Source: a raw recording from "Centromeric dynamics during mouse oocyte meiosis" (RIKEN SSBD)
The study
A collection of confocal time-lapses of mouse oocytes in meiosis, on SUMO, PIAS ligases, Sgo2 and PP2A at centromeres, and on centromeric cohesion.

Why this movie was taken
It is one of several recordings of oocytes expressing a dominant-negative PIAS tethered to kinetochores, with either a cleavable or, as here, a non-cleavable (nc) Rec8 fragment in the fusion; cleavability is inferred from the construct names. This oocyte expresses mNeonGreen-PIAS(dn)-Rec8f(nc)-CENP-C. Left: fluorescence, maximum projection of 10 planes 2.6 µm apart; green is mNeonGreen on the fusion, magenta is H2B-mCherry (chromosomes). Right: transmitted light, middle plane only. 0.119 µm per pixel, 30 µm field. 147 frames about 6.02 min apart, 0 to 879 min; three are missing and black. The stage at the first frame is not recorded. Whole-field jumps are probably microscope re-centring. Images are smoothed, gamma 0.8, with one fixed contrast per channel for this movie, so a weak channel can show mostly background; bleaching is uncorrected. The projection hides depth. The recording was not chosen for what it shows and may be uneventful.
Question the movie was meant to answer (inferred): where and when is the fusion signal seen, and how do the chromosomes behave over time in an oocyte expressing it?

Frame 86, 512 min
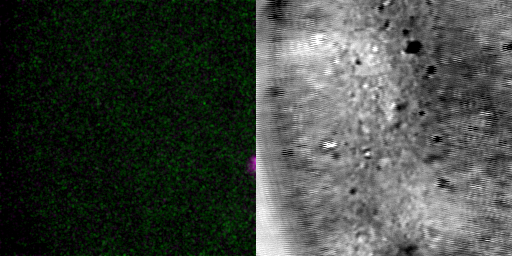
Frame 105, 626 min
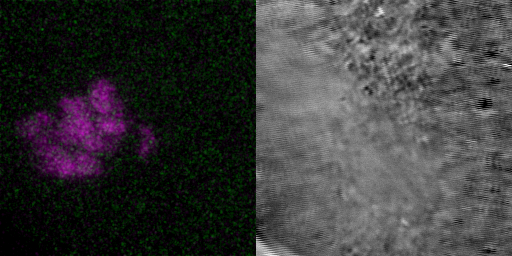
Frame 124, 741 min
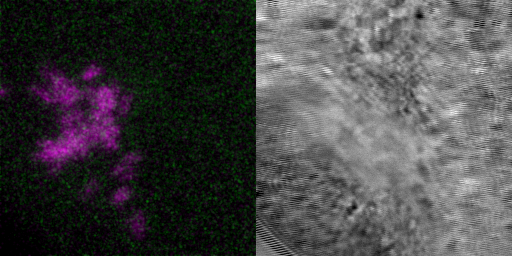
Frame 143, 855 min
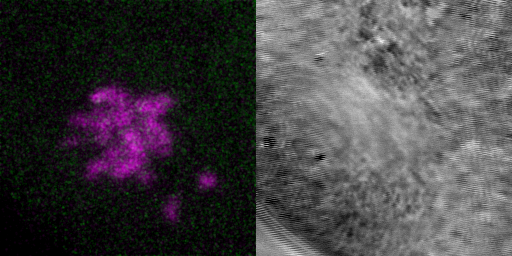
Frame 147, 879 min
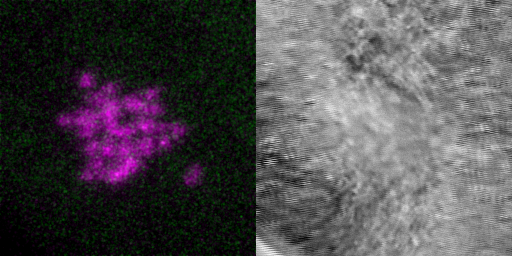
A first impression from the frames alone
After anaphase I the chromosomes scatter for about five hours and shed small, possibly single-chromatid bodies, without forming a metaphase II plate. Frames: the compact set at 548 min lengthens by 566-572 min, breaks up by 602-626 min, and from 650 to 879 min small H2B bodies come and go at a distance from a persistent ragged mass, on both sides at 801-849 min. The notes measured isolated bodies at typically about 2.5% of the visible H2B, half the share expected for one of 20 dyads. Established knowledge: dyads held by centromeric Rec8 normally biorient and wait at a metaphase II plate, while single chromatids cannot biorient. Inference: some sisters lost cohesion at or soon after anaphase I, possibly because a PIAS(dn) that stays tethered weakens Sgo2-PP2A protection. The notes report that two oocytes with the cleavable fusion regathered their chromosomes and two other non-cleavable ones also kept strays, which fits but is a small sample. Failed attachment of intact dyads remains possible.

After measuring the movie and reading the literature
Egg chromosomes scatter as half-size pieces after division
After the first meiotic division in this mouse egg cell the chromosomes do not settle into line but scatter for five hours, with loose pieces about half the size of a normal paired chromosome; this fits sister chromatids coming apart too early, probably the effect the experiment was designed to show, although the pieces' centromeres could not be counted.

The test that would settle this, counting centromeres on each loose body, cannot be run on these movies: the green signal is too weak by then. What follows rests on chromatin size.

After meiosis I a mouse oocyte should keep 20 dyads and align them. In this oocyte about 20 bodies, many two-lobed, are still seen just after anaphase. The set compacts, then from about 566 min pulls out and breaks apart. For five hours a ragged mass persists with small bodies on both sides; strays are present in 33 of 42 usable frames. The observation is confirmed, except that shape alone cannot prove the absence of a plate, because an orderly set seen face-on is just as broad.

Isolated bodies hold 2.6% of visible H2B. The same code reads separate dyads in two cleavable oocytes at 5-6%, and bodies in this oocyte just after anaphase at about 7%, some merged. Overlap in the projection would inflate the stray fraction, and four thresholds agree. The bodies here are therefore about half a dyad, as single chromatids should be, although identity is inferred.

Across oocytes, strays occur in 3 of 3 non-cleavable ones that could be followed and 0 of 2 cleavable ones; a fourth non-cleavable oocyte left the field. That split has a 1 in 10 chance of arising by luck, and scoring was not blind. Sizes in L1 (3.0-4.0%) and L6 (3.6-3.8%) lie between chromatid and dyad, and L6 makes a ragged plate with strays in only 8 of 50 frames. Fusion signal also remains on late chromosomes in the cleavable oocytes. These points speak against a clean, uniform effect.

I favour premature loss of sister cohesion after anaphase I in this oocyte (about 80%), less firmly in all three (about 65%). Failed attachment of intact dyads is the main rival. The cause is not tested, and the reader's Sgo2-PP2A route has no evidence here.

This is probably the designed result. The source appears to be Ding et al. 2018, whose title states that the post-anaphase SUMO pathway maintains centromeric cohesion; PMC12436617 cites it for that and reports single chromatids by another route. The source paper could not be opened, so the match to its Figure 4 is inferred from file names. What might be left is the live course in three oocytes.

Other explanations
1. Intact dyads that fail to attach or congress. For: scattering would look the same; L1 and L6 bodies are intermediate in size; no centromere counts. Against: half-size bodies in the main oocyte by two calibrations. About 12% in the main oocyte, about 25% as a large share in L1 and L6.
2. Projection, depth or threshold effects. For: planes 2.6 µm apart, maximum projection, strays may sit between planes or deeper. Against: overlap in the clumped mass inflates stray fractions; separate dyads sampled the same way read 5-6%; four thresholds agree in the main movie. They could contribute but are unlikely to halve the value (about 5%).
3. General toxicity, light damage or poor oocytes. Expression is not matched and there is no PIAS-inactive control. Cleavable L48, with the same 160701 date code, looks orderly. About 10% as main cause.
4. Polar-body chromatin: possible for some L1 bodies, not for the main movie.

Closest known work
Nearest opened: PMC12436617 (passages). Single sister chromatids on metaphase II spreads when separase escapes cyclin B1 inhibition, in the same meiosis I-II window; it cites Ding et al. for SUMO/PIAS. Differs in cause and uses fixed spreads.
PMC8629431 (opened, passages): live conversion to single chromatids after meiosis I when centromeric cohesin is removed. Same product, different cause.
PMC9194678 (opened, passages): oocyte SUMO localisation; reference for Ding et al.; no cohesion assay in the passages seen.
Ding et al. 2018: no PMC id found, not opened; probably the same recordings and conclusion.
PMC5612927 and PMC5454377 (abstracts only): cohesin protection loss with Mps1 inhibition in meiosis I; premature sister separation with low securin in ageing.
Left as new: at most the live course and variation between oocytes in three cells, which the source may also show.

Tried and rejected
Centromere counting from green: too weak late. Plate versus scatter from H2B shape: does not discriminate, a face-on plate is also broad. Peak counts as chromatid counts: unreliable in clumps. First stray metric: false hits in cleavable L36 (17/65), replaced by grouping across 2 µm gaps (0/65). Anaphase calibration in the other oocytes: both sets overlap or bodies merge, values 2.3-13%, not used; in the main movie 83-84 were used because one set of about 20 bodies is visible, with only 6-7 isolated bodies per frame. Fusion loss in cleavable oocytes: confounded by compaction and per-movie contrast. L23: leaves the field. DOI lookup failed.

